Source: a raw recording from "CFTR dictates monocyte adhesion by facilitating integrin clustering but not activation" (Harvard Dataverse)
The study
The authors ask how the chloride channel CFTR, mutated in cystic fibrosis, affects integrin-dependent monocyte adhesion. Flow-chamber movies were recorded on three days, with or without the chemokine CCL2 and with 0, 10 or 50 µM CFTR inhibitor.

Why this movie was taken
It is one of many short fields from the adhesion assay, here with CCL2 and 50 µM inhibitor (compound and timing not recorded). The file name gives the assay, not the behaviour of each cell. The monocytes' source is not recorded; other folders use human blood monocytes. The paper describes a chamber coated with P-selectin and ICAM-1. Single panel, transmitted light with DIC-like relief; no fluorescence, so integrins cannot be seen. Dark bands at top and bottom appear to be channel walls. Flow runs right to left (inferred). 512 x 512 px, about 0.97 µm per pixel (inferred); 30 raw frames, 0.1 s apart (inferred), 0 to 2.9 s, fixed contrast, no registration. No addition during the movie is recorded. Shear stress and time since flow began are unknown, and cell density varies between fields, so one field cannot show a treatment effect.

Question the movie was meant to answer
Under flow with CCL2 and CFTR inhibitor, which monocytes stay in place, which move, and how?

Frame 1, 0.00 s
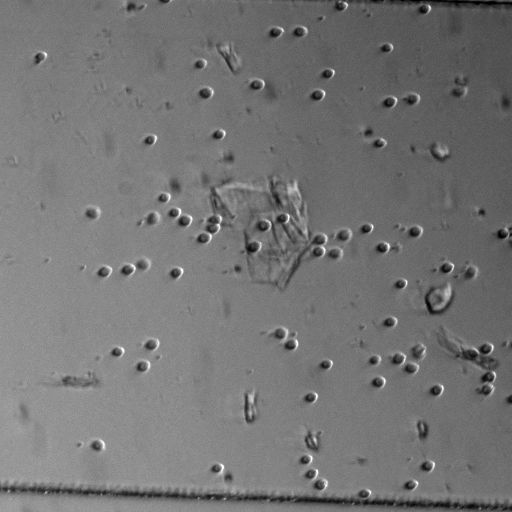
Monocytes leave the bloodstream by stages, and this chamber reproduces the early ones on a coated floor. In other work, PSGL-1 on the monocyte forms short-lived bonds with P-selectin, so the cell tethers and rolls while flow pushes it along. CCL2 then acts through CCR2 to switch integrins, chiefly LFA-1 and perhaps Mac-1 and here engaging ICAM-1, to a high-affinity state that can arrest the cell. The experiment asks whether this switch, or the strength of the resulting bond, depends on CFTR, here exposed to 50 µM inhibitor; the integrins themselves are invisible, so displacement is the readout.

At this moment several dozen monocytes lie scattered between the channel walls, singly and in small groups. Most are compact and round, about 10–12 µm across, with no obvious flattening or broad lamellipodia, so they have not visibly spread. That shape fits rolling, recent arrest or merely settling. A few softer-edged cells probably sit at a different height, perhaps not on the coating. Monocytes clustered at the large folded sheet in mid-channel, probably debris, could be held by that obstacle rather than by integrins. One frame cannot separate bound from moving cells; over the next 2.9 s, those advancing leftward with the inferred flow should distinguish themselves.

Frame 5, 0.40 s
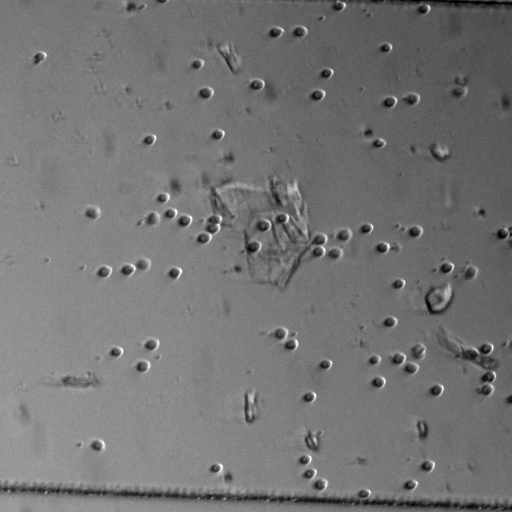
The monocytes are separating into two behaviours: most hold their place while about a third creep downstream. The fastest is in the small group just downstream of the folded sheet: it slips off a stationary neighbour, covering about 3 µm between 0.1 and 0.3 s and 3.5 µm in all. Another, well above the sheet, advances about 3 µm, while most movers gain only 0.5–1.5 µm, small but clearly more than the stationary cells, which shift by less than 0.2 µm. Debris also stays fixed, so this is not stage drift, and the shared direction supports the inferred flow.

The movers stay in focus and slide less than a cell diameter, which probably means rolling: P-selectin bonds breaking at the rear as new ones form in front. Rotation cannot be resolved, and without the shear stress, slow unbound drift along the floor is not excluded. Many movers look somewhat smaller than the stationary cells, so subtype or drag could contribute.

Stationary cells fit integrin arrest, but 0.4 s could also be a pause in rolling. Those touching the sheet remain uninformative. With inhibitor present, some cells clearly still hold.

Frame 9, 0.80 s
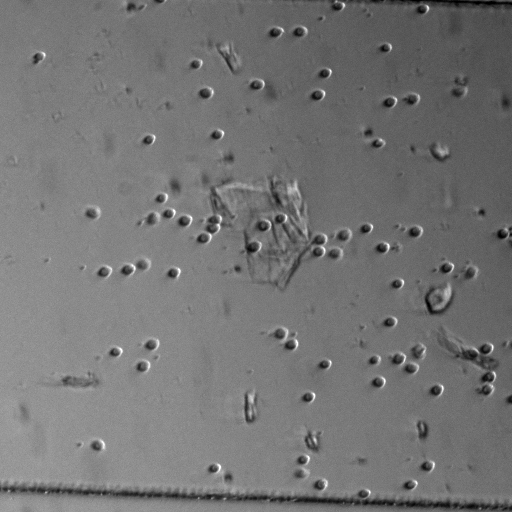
One monocyte suddenly slips: the middle cell of a trio beside the lower channel wall creeps at first, then jumps downstream, covering about 8.5 µm, nearly 6 µm of it in the last 0.1 s. Several of its bonds have probably failed together. It also looks soft-edged in this frame; blur from moving half a cell diameter within one frame interval explains that as well as lift-off from the floor would. Whether it is still attached is not yet known. Its lower neighbour holds, but its upper neighbour also quickens, gaining about 1.2 µm in the last 0.2 s, so a small local disturbance or an effect of the passing cell is possible; the rest of the field shows no surge. Too few bonds on this cell remains the likelier cause.

Elsewhere the slow movers continue, mostly advancing 0.5–2 µm (about 1–5 µm/s), which supports sustained rolling. They are again mainly the smaller cells, while most larger ones hold for a second interval, as stable arrest predicts. One small cell overlying the folded sheet also creeps, so contact with the sheet does not immobilise every cell. The inhibitor cannot be blamed for one slip without a control.

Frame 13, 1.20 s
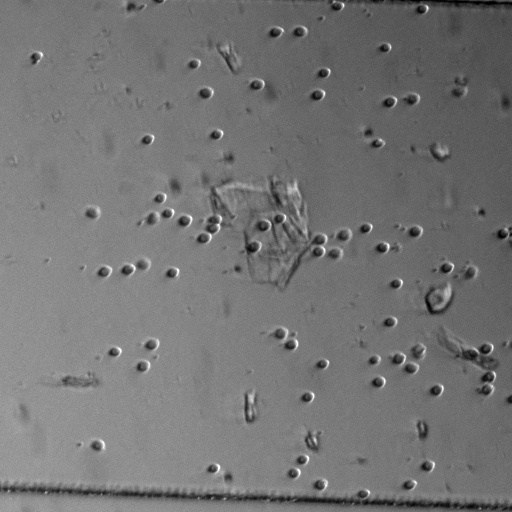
The monocyte that slipped beside the lower wall is braked again. It travels another 7 µm, with more than half of that in the first 0.1 s, and then slows by stages, from about 44 to 18, 8 and 3 µm/s, as its outline sharpens. The gradual stop suggests that resistance builds over several bonds, or over stretching membrane tethers, rather than through one abrupt catch; new P-selectin bonds are the likely brake, perhaps helped by integrins. The cell has not been carried away, so it either stayed partly attached or rebound at once. It has not arrested, and neither bond type is visible.

The neighbour above it creeps about 0.5 µm while the one below holds, so bond number probably differs cell by cell. Elsewhere most of the same movers advance about 0.5–1.5 µm, while the isolated one farthest downstream and one well below the sheet each gain more than 2 µm, faster than before. Most larger cells hold for a third interval, which strengthens the case for firm adhesion. With inhibitor present this monocyte can evidently recover from a slip, but this field alone cannot say whether the inhibitor makes slipping more common.

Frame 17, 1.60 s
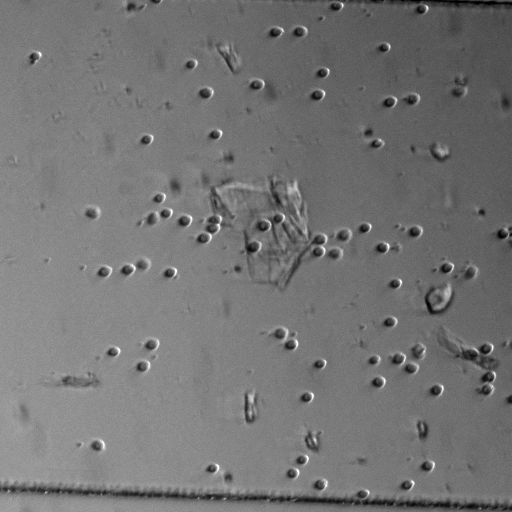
The retethered monocyte beside the lower wall is still losing ground slowly: it creeps only about 1 µm in 0.4 s, without another jump. The new bonds, whichever they are, have restored slow rolling but not arrest. Its lower neighbour still holds.

The other movers remain attached too, but at differing speeds. One small cell near the smaller fragment above the folded sheet advances about 3 µm (7–8 µm/s), as does one at the upper wall, while another well below the sheet gains 2–3 µm; most others gain 0.5–1.5 µm. A monocyte by the lower wall, upstream of the trio, had crept barely 0.6 µm in the first 0.8 s and now covers 2 µm, so a nearly stalled roller can speed up again. Just downstream of the sheet, a cell advances 2 µm and a small body emerges at its trailing edge. It could be a membrane remnant or tether anchor, or simply a platelet or debris uncovered as the cell passes.

Most larger cells, including the pair near the upper wall, hold for a fourth interval. They remain round, so any integrin arrest has not visibly progressed to spreading, which usually takes minutes. With inhibitor present, firm holding persists, but its strength relative to untreated cells is unknown.

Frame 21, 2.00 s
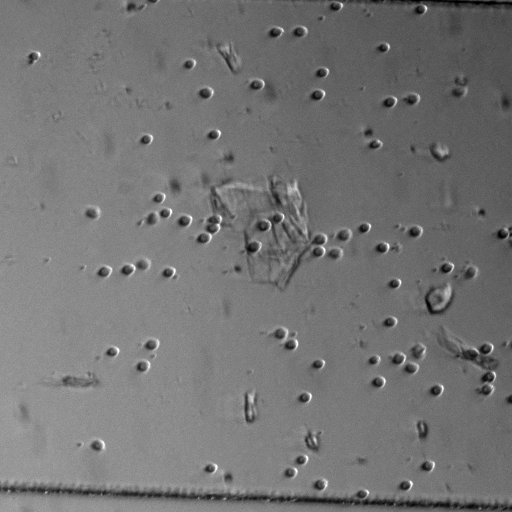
The moving monocytes keep rolling without arresting, and individual cells are changing speed. The small cell near the fragment above the folded sheet slows from about 3 µm to 1.5 µm in 0.4 s, while the retethered one beside the lower wall advances about 2 µm after creeping only 1 µm before. The small cell upstream of the upright fragment also speeds up, from 0.6 to 2 µm. Stationary cells stay within a fraction of this, so the differences are real, and they favour a fluctuating number of bonds: size and drag barely change in a cell, and steady unbound drift should be more even. The movers do not speed up or slow down together, which argues against irregular flow across the field.

The slipped cell has now been held for about a second without arresting, so its bonds, probably mainly P-selectin, brake it but integrins have not visibly stopped it. Its lower neighbour and most larger monocytes, including the upper-wall pair, hold for a fifth interval. No cell visibly switches from rolling to firm arrest, which leaves any inhibitor effect on that step untested here.

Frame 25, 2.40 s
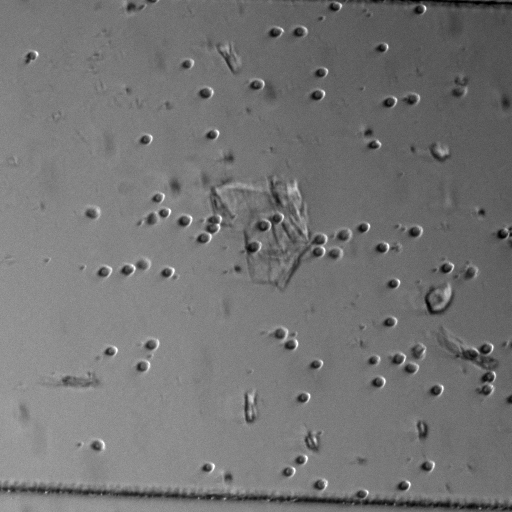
The two behaviours are now persistent: the same monocytes, mainly smaller ones, keep rolling while the same, mostly larger, cells hold for a sixth interval, including the upper-wall pair. In 2.4 s a typical roller has covered about 6–7 µm, half a cell diameter or so, and the faster ones a full diameter, whereas the holders have shifted by less than 0.2 µm. The holders are therefore unlikely to be merely pausing between slips. Integrin–ICAM-1 arrest remains the leading explanation, although nonspecific sticking would look the same.

The retethered monocyte beside the lower wall advances about another 2 µm without a leap, still braked but not arrested; its upper neighbour barely moves and its lower one holds. The isolated cell farthest downstream gains 2–3 µm in small, spread-out steps, as expected if bonds are replaced as fast as they break. The single cell near the lower wall downstream of that trio gains as much but in a burst, moving over 2 µm in the first 0.2 s before slowing to a creep, so it probably lost several bonds at once. Still, no roller visibly arrests and no holder releases. CCL2 may already have acted on the holders before recording, so the inhibitor's effect on arrest remains untested here.

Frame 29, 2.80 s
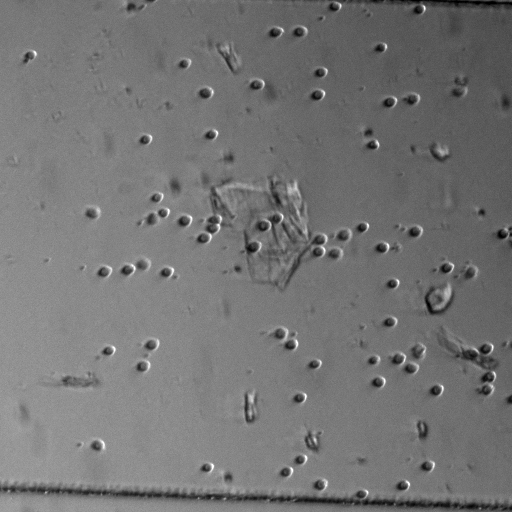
The moving monocytes are still exchanging bonds rather than arresting, and one shows the uneven gait expected of that. The small cell upstream of the upright fragment, well below the folded sheet, slips 3–4 µm, about 3 µm of it in the first 0.2 s, then falls back to the slow creep it had before. Its neighbours show no matching surge, so it probably lost a few bonds and was braked by others. This is a smaller version of the earlier slip near the lower wall, and the return to creeping is not arrest.

The small cell near the fragment above the folded sheet also gains about 3 µm. The retethered monocyte advances 2–3 µm while its upper neighbour barely moves and its lower one holds. About 1.6 s after recapture, it remains braked without visible arrest. Most larger cells, including the upper-wall pair, hold for a seventh interval and stay round.

So with CCL2 and inhibitor, this field contains both firm holders and slow rollers, but no confirmed conversion between them. Whether CFTR inhibition shifts that balance requires matched control fields and longer tracks.

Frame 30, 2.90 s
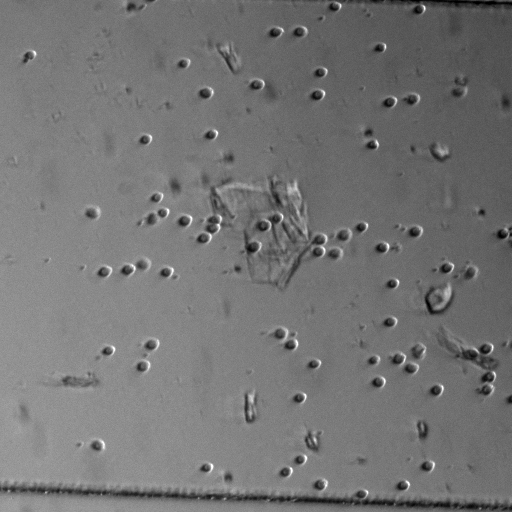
In this last 0.1 s the monocytes keep to the same two behaviours: the rollers are still probably trading bonds, and the holders stay put. The largest move comes from a small cell just upstream of the folded sheet, which had been one of the slowest and now slips about 0.9 µm, its biggest step so far; it shows that slow creep need not be a step toward arrest. The small cell near the fragment above the sheet and another well below the sheet each edge downstream by 0.7–0.8 µm. The retethered monocyte beside the lower wall moves about 0.4 µm, its usual creep. The cell that had just slipped upstream of the upright fragment also only creeps, which does not show that integrins have arrested it.

The upper-wall pair and most larger cells hold, still round. The 2.9 s record therefore ends with stable holding and slow, uneven rolling side by side under CCL2 and inhibitor. It cannot show whether the rollers failed to activate integrins, failed to cluster them (the step reported to be defective in CFTR-deficient monocytes, PMC13685610), had yet to meet enough chemokine, or were limited by CFTR inhibition in some other way.

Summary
Monocytes in flow are held by two kinds of bond. In other work, short-lived P-selectin–PSGL-1 bonds let a cell roll, and CCL2 then activates integrins that can arrest it on ICAM-1. Here, with CCL2 and CFTR inhibitor, both behaviours appear side by side. From 0.00 to 2.90 s most monocytes hold position to within about 0.2 µm, including the pair near the upper wall, and they stay round, so arrest has not visibly led to spreading. Roughly a third creep downstream, typically 3–16 µm in 2.9 s (median about 7 µm, or 2.5 µm/s), at changing speeds that suggest bonds breaking and being replaced.

One monocyte beside the lower wall shows this most clearly. It slips suddenly just before 0.80 s at up to about 60 µm/s, slows by stages until 1.20 s, then creeps to the end, about 25 µm in all. Smaller slips occur just downstream of the sheet at 0.1–0.3 s, near the lower wall at about 2.0–2.2 s and upstream of the upright fragment at 2.4–2.6 s; each cell then returns to creeping. No roller is confirmed to arrest, and no fully stationary cell releases, although a few nearly stalled creepers speed up.

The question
The movie answers it partly. Comparing 0.00 with 2.90 s clearly separates monocytes that stay from those that move, and fixed debris excludes stage drift. The stayers are mostly larger, whereas the movers are mainly smaller and share one direction. Movers change speed independently, so a field-wide flow surge is unlikely. The 0.40–1.60 s frames show how one cell slips and is recaptured.

The mechanism is less certain. Slow, uneven movement fits P-selectin rolling, but rotation is unresolved. Holding fits integrin arrest, but nonspecific sticking or, for some cells, contact with the sheet would look similar. Same-day fields without CCL2 also contain holders, with or without inhibitor, so holding alone does not prove a response to CCL2. The share of movers ranges from about 10 to 40% among three fields with this treatment, and is about half or more in three fields without CCL2. With so few fields, unknown shear and short tracks, the inhibitor's effect on adhesion cannot be judged.

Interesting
First, smaller monocytes mainly roll while larger ones hold. The sizes overlap, but the difference holds here (median outline, including its halo, about 14 against 16 µm) and in five other fields, with or without CCL2, so it is unlikely to be specific to this treatment. The small cells could be a subset with less CCR2 or integrin, contaminating lymphocytes, or cells with different contact area and drag; clustered cells could also inflate the larger sizes. I am fairly sure of the trend, but not of its cause. Labelling CD14, CD16, CCR2 and a lymphocyte marker would test it.

Second, individual rollers drift in speed without a common trend. One just downstream of the sheet covers about 5 µm by 0.80 s, 3 µm of it in one early slip, but only 1–2 µm from 1.60 to 2.40 s, as it nears a stationary soft-edged monocyte. Bonds may be accumulating before arrest, or the neighbour may obstruct it or shelter it from flow. Others speed up, including one by the lower wall that had almost stalled, and the median pace is steady throughout, so I doubt the field is moving toward arrest. Longer tracks with LFA-1 blockade, comparing isolated and paired cells, would help.

Third, the lower-wall monocyte is braked within about 0.4 s, gradually rather than abruptly. Membrane tethers could do this: in neutrophils on P-selectin each tether break gives a small jump and several within half a second a large one (PMC4928115), and CCL2-stimulated monocytic cells form long tethers on VCAM-1 (PMC3656870). Another roller leaves a small body behind at its trailing edge from about 1.3 s, possibly a membrane remnant or tether anchor, possibly just a platelet or debris. Simple rebinding suffices for the recapture, so I hold the tether idea only moderately. Fast membrane-dye imaging with P-selectin or integrin blockade could distinguish them.

